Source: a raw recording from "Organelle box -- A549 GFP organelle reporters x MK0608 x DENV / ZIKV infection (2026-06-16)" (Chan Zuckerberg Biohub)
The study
Live human lung A549 cells carrying one GFP organelle marker and one mCherry virus reporter are imaged in 3D on a spinning-disk confocal, uninfected or infected with dengue or Zika virus, with the replication inhibitor MK-0608 or its solvent DMSO.

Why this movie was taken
It is one of 16 fields of the Zika plus DMSO (no antiviral) condition; companion wells are Zika plus MK-0608, and uninfected with either. Fields of one well may overlap and are not independent replicates. Top left: GFP-TOMM20 (mitochondrial outer membrane), a maximum projection that may miss part of the cell depth. Top right: label-free phase, one plane. Bottom left: mCherry pAL17, a Zika translocation sensor; from general knowledge, such sensors sit on the endoplasmic reticulum and are designed to enter the nucleus when cut by viral protease. Bottom right: merge, GFP green, mCherry magenta. Four frames, 0, 6, 12 and 18 h after the first; filming began a few hours after virus was added (exact delay and dose not given). 0.353 µm per pixel. Gamma 0.7, fixed contrast; bright parts can saturate. No bleaching, drift or focus correction. Cells can move, divide or detach unseen between frames.

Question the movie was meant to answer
Do sensor location, mitochondrial arrangement and cell appearance change over 18 h in Zika-exposed cells without antiviral, and does this differ between cells?

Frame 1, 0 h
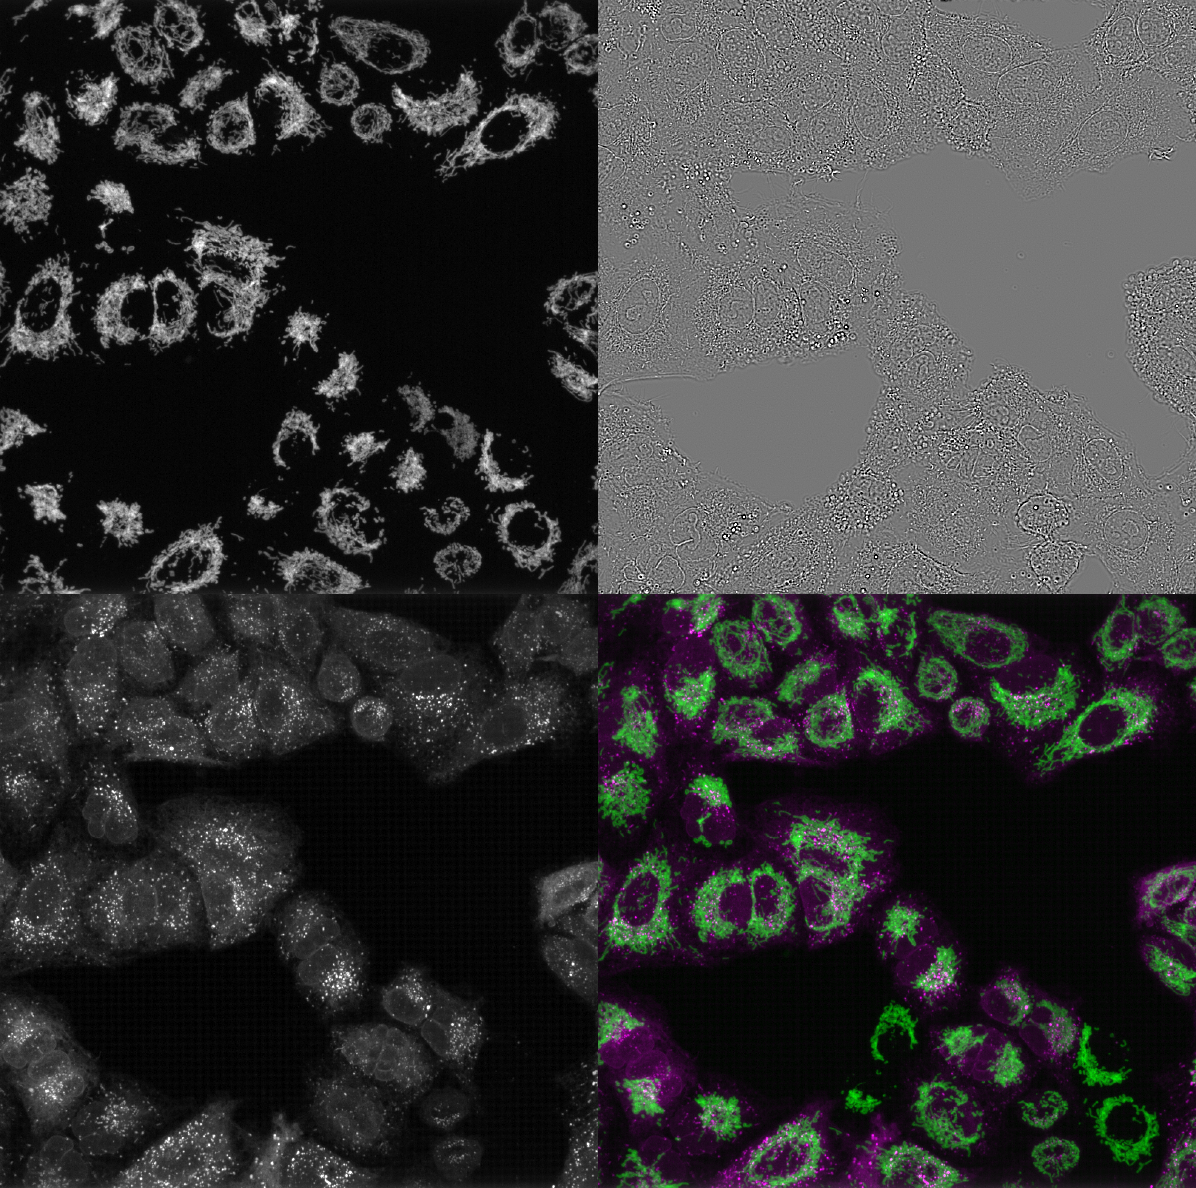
These A549 cells, a lung epithelial line, carry two reporters. TOMM20 marks the outer membrane of the mitochondria, which make ATP and are a platform for antiviral MAVS signalling. The pAL17 sensor should stay tethered to the ER until the Zika protease, NS2B-NS3, cuts it and frees mCherry to enter the nucleus. Zika translates and replicates its RNA on ER membranes, so nuclear sensor would report viral protein production inside a cell, whereas virus merely being present would not. With only DMSO, nothing blocks replication.

At this point the cells show no clear sign of protease activity: the sensor lies in cytoplasmic haze, in bright puncta (possibly lysosomal or aggregated mCherry) and as thin rims around nuclei, as expected for ER continuous with the nuclear envelope. No nucleus clearly stands out above its cytoplasm. That fits an early stage, but also cells that are not infected. A few cells beside the lower gap and toward the lower right have mitochondria but almost no sensor, so they cannot report infection.

The cells form flat, spread islands with bare gaps. Most keep tubular mitochondria around the nucleus, while others gather them into compact clusters on one side. The sensor rims already outline several lobed or indented nuclei, often beside such clusters. Two small round cells at the lower right, joined by a narrow neck, are probably daughters finishing division; a bleb-covered cell at the right edge may be stressed. This diversity precedes any visible sensor response, so neither mitochondrial nor nuclear shape alone can identify infection.

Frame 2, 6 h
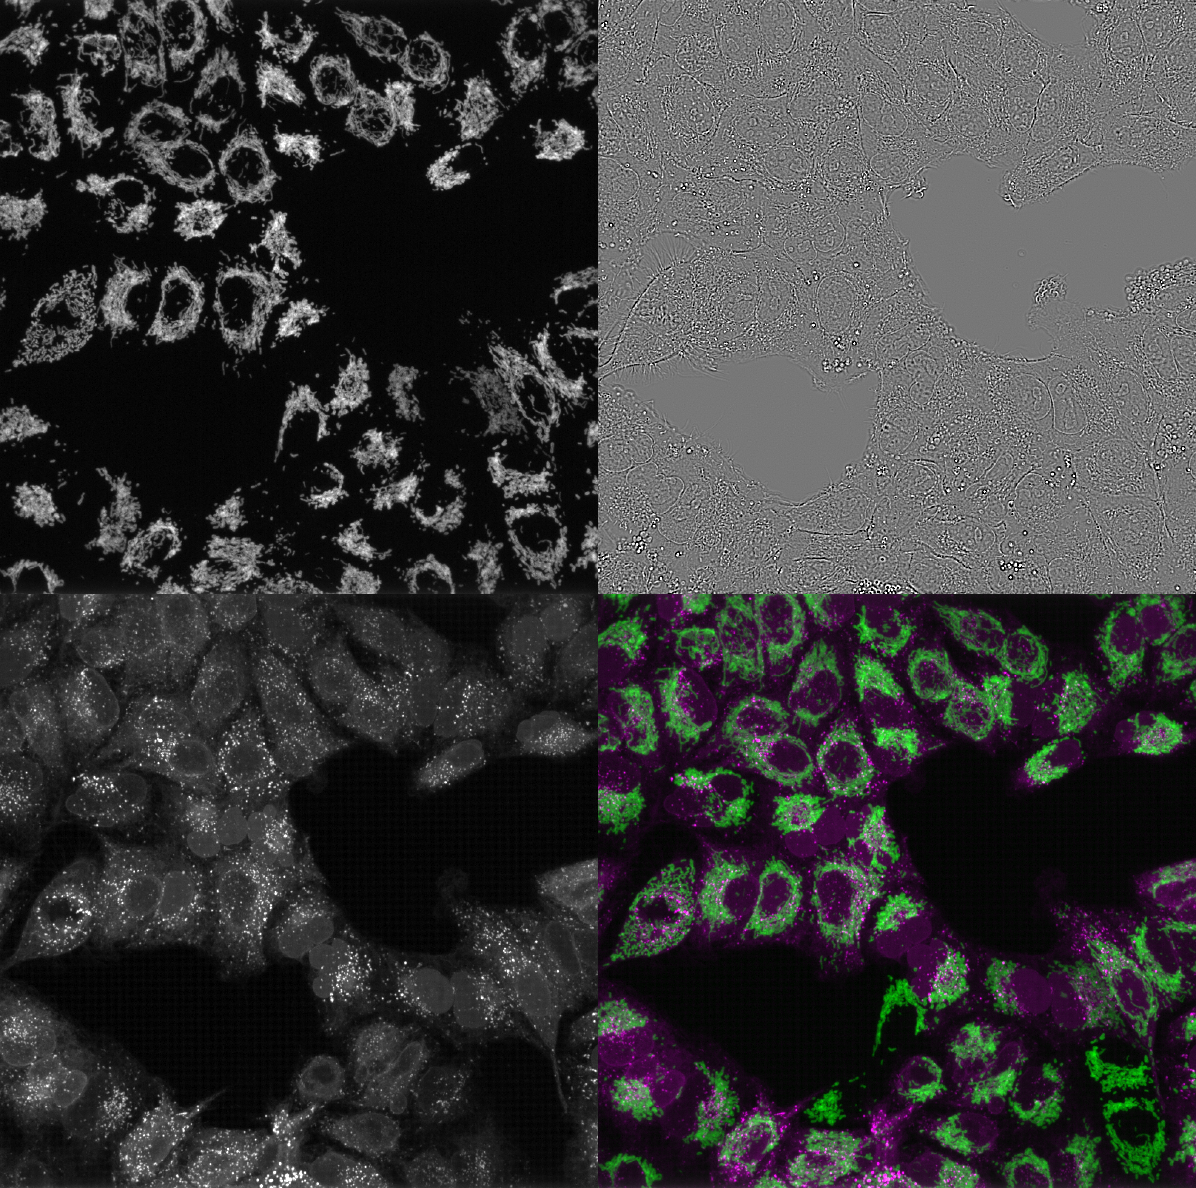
A subset of cells may now be starting to release sensor into the nucleus, as expected if Zika has begun making active protease. In the middle of the field and along the edge of the gap, several nuclei appear as smooth, even mCherry discs slightly brighter than the surrounding cytoplasm, while many neighbours keep darker nuclei and cytoplasmic puncta. The difference is modest, and thin cytoplasm around a thick nucleus could exaggerate it, so this is suggestive rather than proof of cleavage.

Several cells with these discs hold their mitochondria in a compact cluster beside the nucleus. ER remodelled for replication might crowd organelles this way, but similar clusters existed at 0 h. One elongated cell on the left has short, separate mitochondria and a dark nucleus, so fragmentation does not track the sensor.

The cells remain motile and attached: they have spread into the gaps and joined the lower and right-hand islands. Widespread death is not evident. The sensor-poor cells remain uninformative.

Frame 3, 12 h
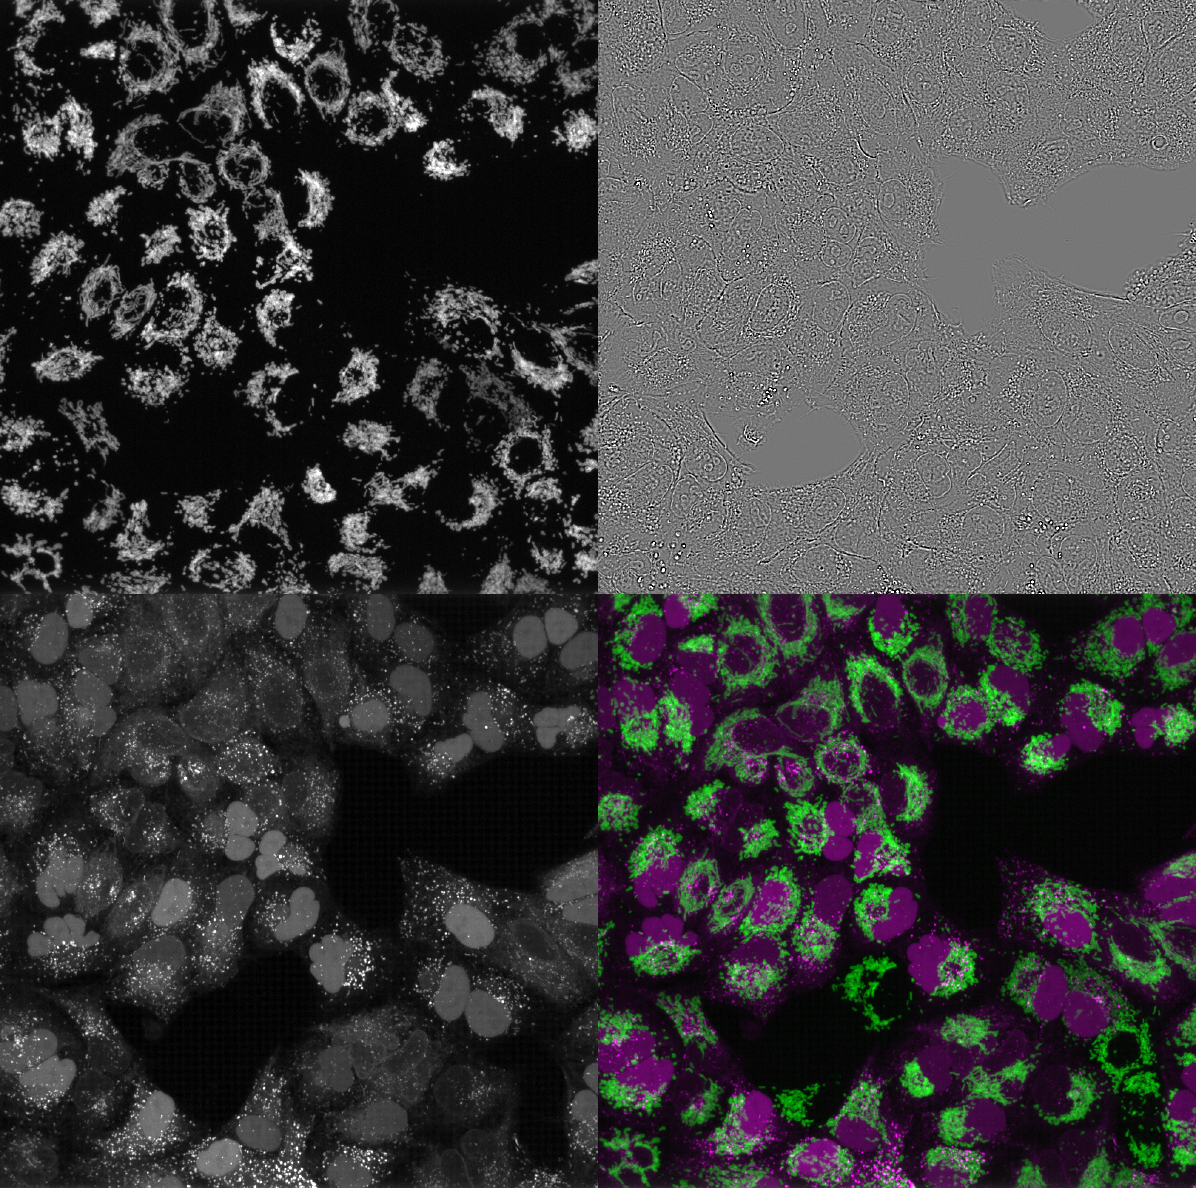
Zika protease has probably now become active in many cells: sensor fills their nuclei, about 17 of them more than three times brighter than their surroundings. Several nuclei that were faint discs at 6 h are now bright; in the pair below the right-hand gap, recognisable by their dim TOMM20, nuclear sensor has roughly doubled, which strengthens the earlier reading. Around many bright nuclei the cytoplasmic haze has thinned, although puncta remain, as expected if sensor leaves the ER for the nucleus. The response is unsynchronised, as different infection times or doses would predict: neighbours with dark nuclei remain, especially in the upper middle.

Several positive nuclei are kidney-shaped or lobed, curving around a compact mitochondrial cluster. Zika gathers its replication vesicles on one side of the nucleus in A549 cells (PMC13288479), which could press on it. But sensor rims outlined lobed nuclei beside similar clusters here at 0 h, and uninfected wells have them too, so filling may mainly make an existing shape conspicuous.

Mitochondria have become shorter and more granular in many positive cells, while some dark-nucleus cells keep long tubules. The link is loose: sensor-poor cells also show short mitochondria, and their infection status is unknown.

The cells still migrate, narrowing both gaps, without widespread detachment.

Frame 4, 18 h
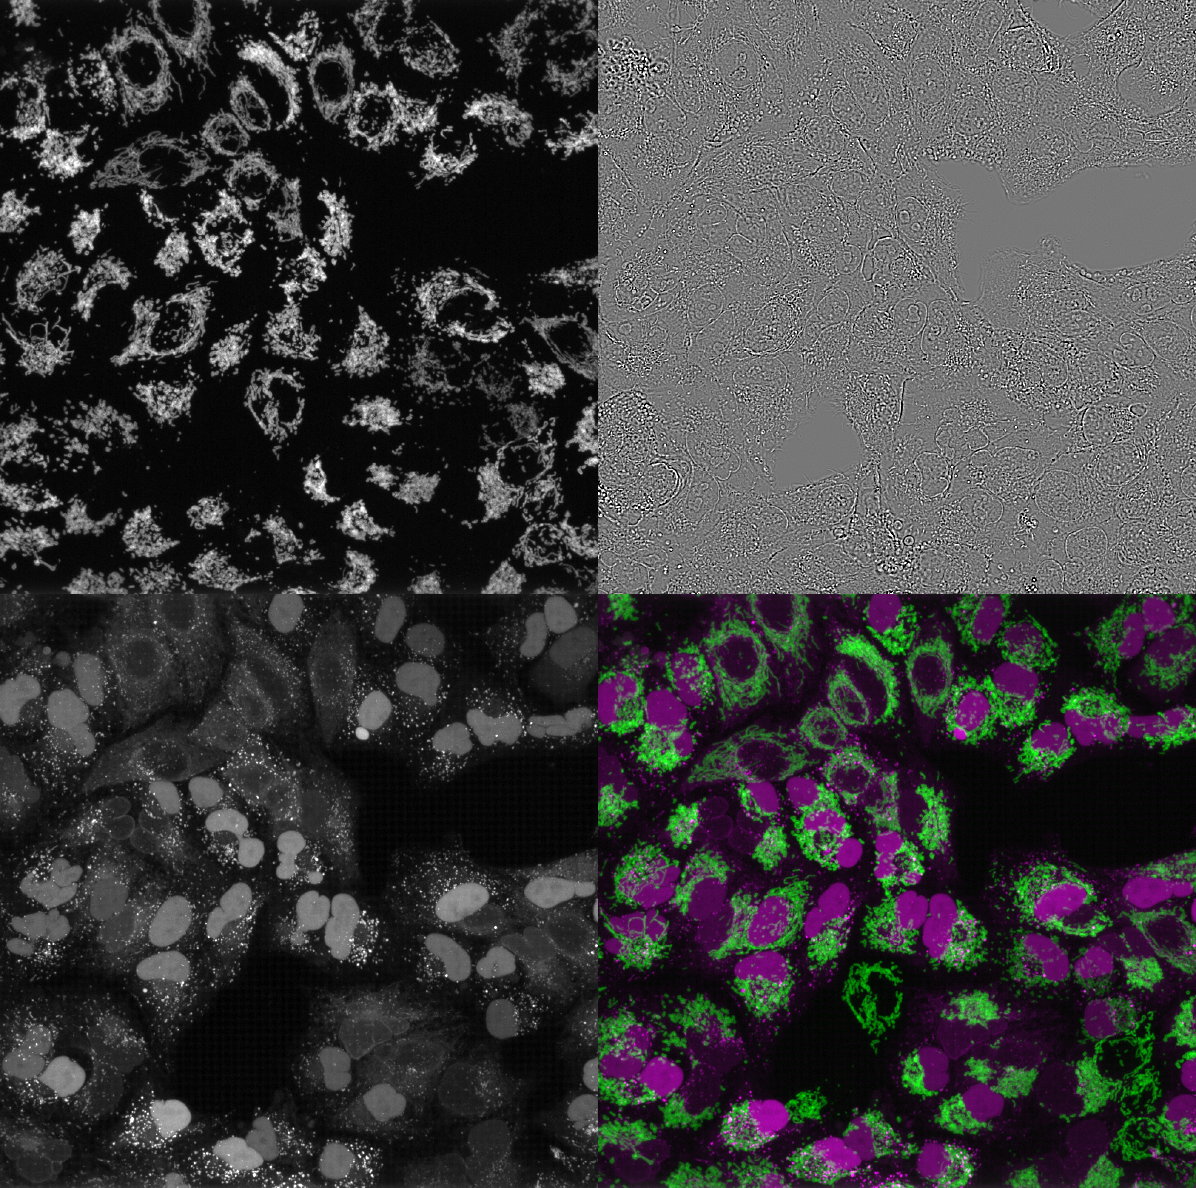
Zika protease activity has probably reached detectable levels in more cells, and cleaved sensor has accumulated further in cells that had only begun to respond: clearly bright nuclei rise from about 17 to 30. New bright nuclei appear in the centre, and dim nuclei above the lower gap now stand out clearly. Positive cells have little cytoplasmic haze left, while dark-nucleus cells keep theirs, so the sensor has moved rather than simply brightened. Delayed infection or slower replication could explain the stagger; spread from neighbours is possible, but the frames cannot show it.

The upper-middle group still keeps sensor out of its nuclei and has long, networked mitochondria, whereas many positive cells hold short, granular ones, with connected stretches about half as long. This strengthens the link to mitochondrial shape, perhaps through altered fission or organelle crowding. It is still not a rule: some positive cells retain tubules around the nucleus, and some cells with dark nuclei in the lower island have compact mitochondria.

The cells keep closing the gaps, so most tolerate this stage. At the upper left, a refractile, blebbed body with blurred TOMM20 may be a dying or detaching cell. A vesicle-rich surface covers a sensor-positive group at the lower left, but the right edge had a similar surface at 0 h and uninfected cells show it too, so it is not a specific sign of viral damage.

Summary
Zika translates its proteins at the ER. The tethered pAL17 sensor is designed to be cut there by the viral protease, letting mCherry enter the nucleus, so nuclear mCherry reports viral protein activity cell by cell. At 0 h the A549 cells kept sensor in cytoplasmic haze, puncta and nuclear rims, with no nucleus clearly above its surroundings. At 6 h some nuclei became faint, even discs, a possible first release. By 12 h about 17 nuclei, and by 18 h about 30, stood more than threefold above their surroundings, while their cytoplasmic haze thinned; an upper-middle group and some lower-island cells stayed dark. This stagger probably reflects different infection times, doses or replication rates.

TOMM20-marked mitochondria varied from the start. By 12–18 h many sensor-positive cells held short, granular mitochondria, whereas the upper-middle dark-nucleus cells kept long networks. ER remodelling could crowd organelles this way, but the ER is not resolved. Cells kept migrating and narrowing the gaps, without widespread detachment.

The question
Sensor location clearly changes and clearly differs between cells: nuclei are dark at 0 h, ambiguous at 6 h, and many are bright at 12 and 18 h beside dark neighbours. A second field of this well does the same. In one field each, uninfected wells with DMSO or MK-0608 show no convincing filling, and Zika plus MK-0608 shows fewer, later and mostly dimmer bright nuclei. This ties the change to Zika and suggests that replication drives most of it, although MK-0608 did not abolish it. Mitochondrial arrangement is answered partly. Granular forms accompany bright nuclei, and uninfected fields keep many tubules at 18 h; compact clusters are uninformative, because they exist at 0 h and in uninfected cells. Some positive cells keep tubules, and sensor-poor cells cannot be scored. Cell appearance changes least: cells spread and stay attached, apart from one possibly dying cell at the upper left at 18 h. Bleb-rich surfaces are not specific, and gaps also narrow in uninfected wells. Six-hour gaps prevent following every cell.

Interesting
1. Many sensor-positive nuclei are kidney-shaped or multilobed at 12–18 h, and at the left edge at 18 h mitochondria appear to run between lobes. Sensor rims show lobed nuclei here at 0 h and in uninfected cells, so much of this is pre-existing shape made visible by filling. One-sided clustering of Zika replication vesicles, known in A549 cells (PMC13288479), might deepen it. The shapes are clear; confidence in a viral cause is low. Test by measuring nuclear shape with DNA and lamin stains in infected and uninfected cells, with viral double-stranded RNA staining.

2. Sensor-negative cells form a contiguous upper-middle patch with long mitochondria. They could be uninfected, protected by local interferon, or a clone with low susceptibility. Confidence is high for the patch, low for any cause. Test by staining viral RNA and interferon-response proteins, and by blocking JAK signalling.

3. Sensor-positive cells at the gap edges remain spread while the gaps shrink from about 19% to 4% of the field, suggesting that protease activity does not immediately stop adhesion or movement. Confidence is moderate, because division or uninfected neighbours could close the gaps. Test by tracking nuclei every few minutes and comparing speed before and after sensor entry.

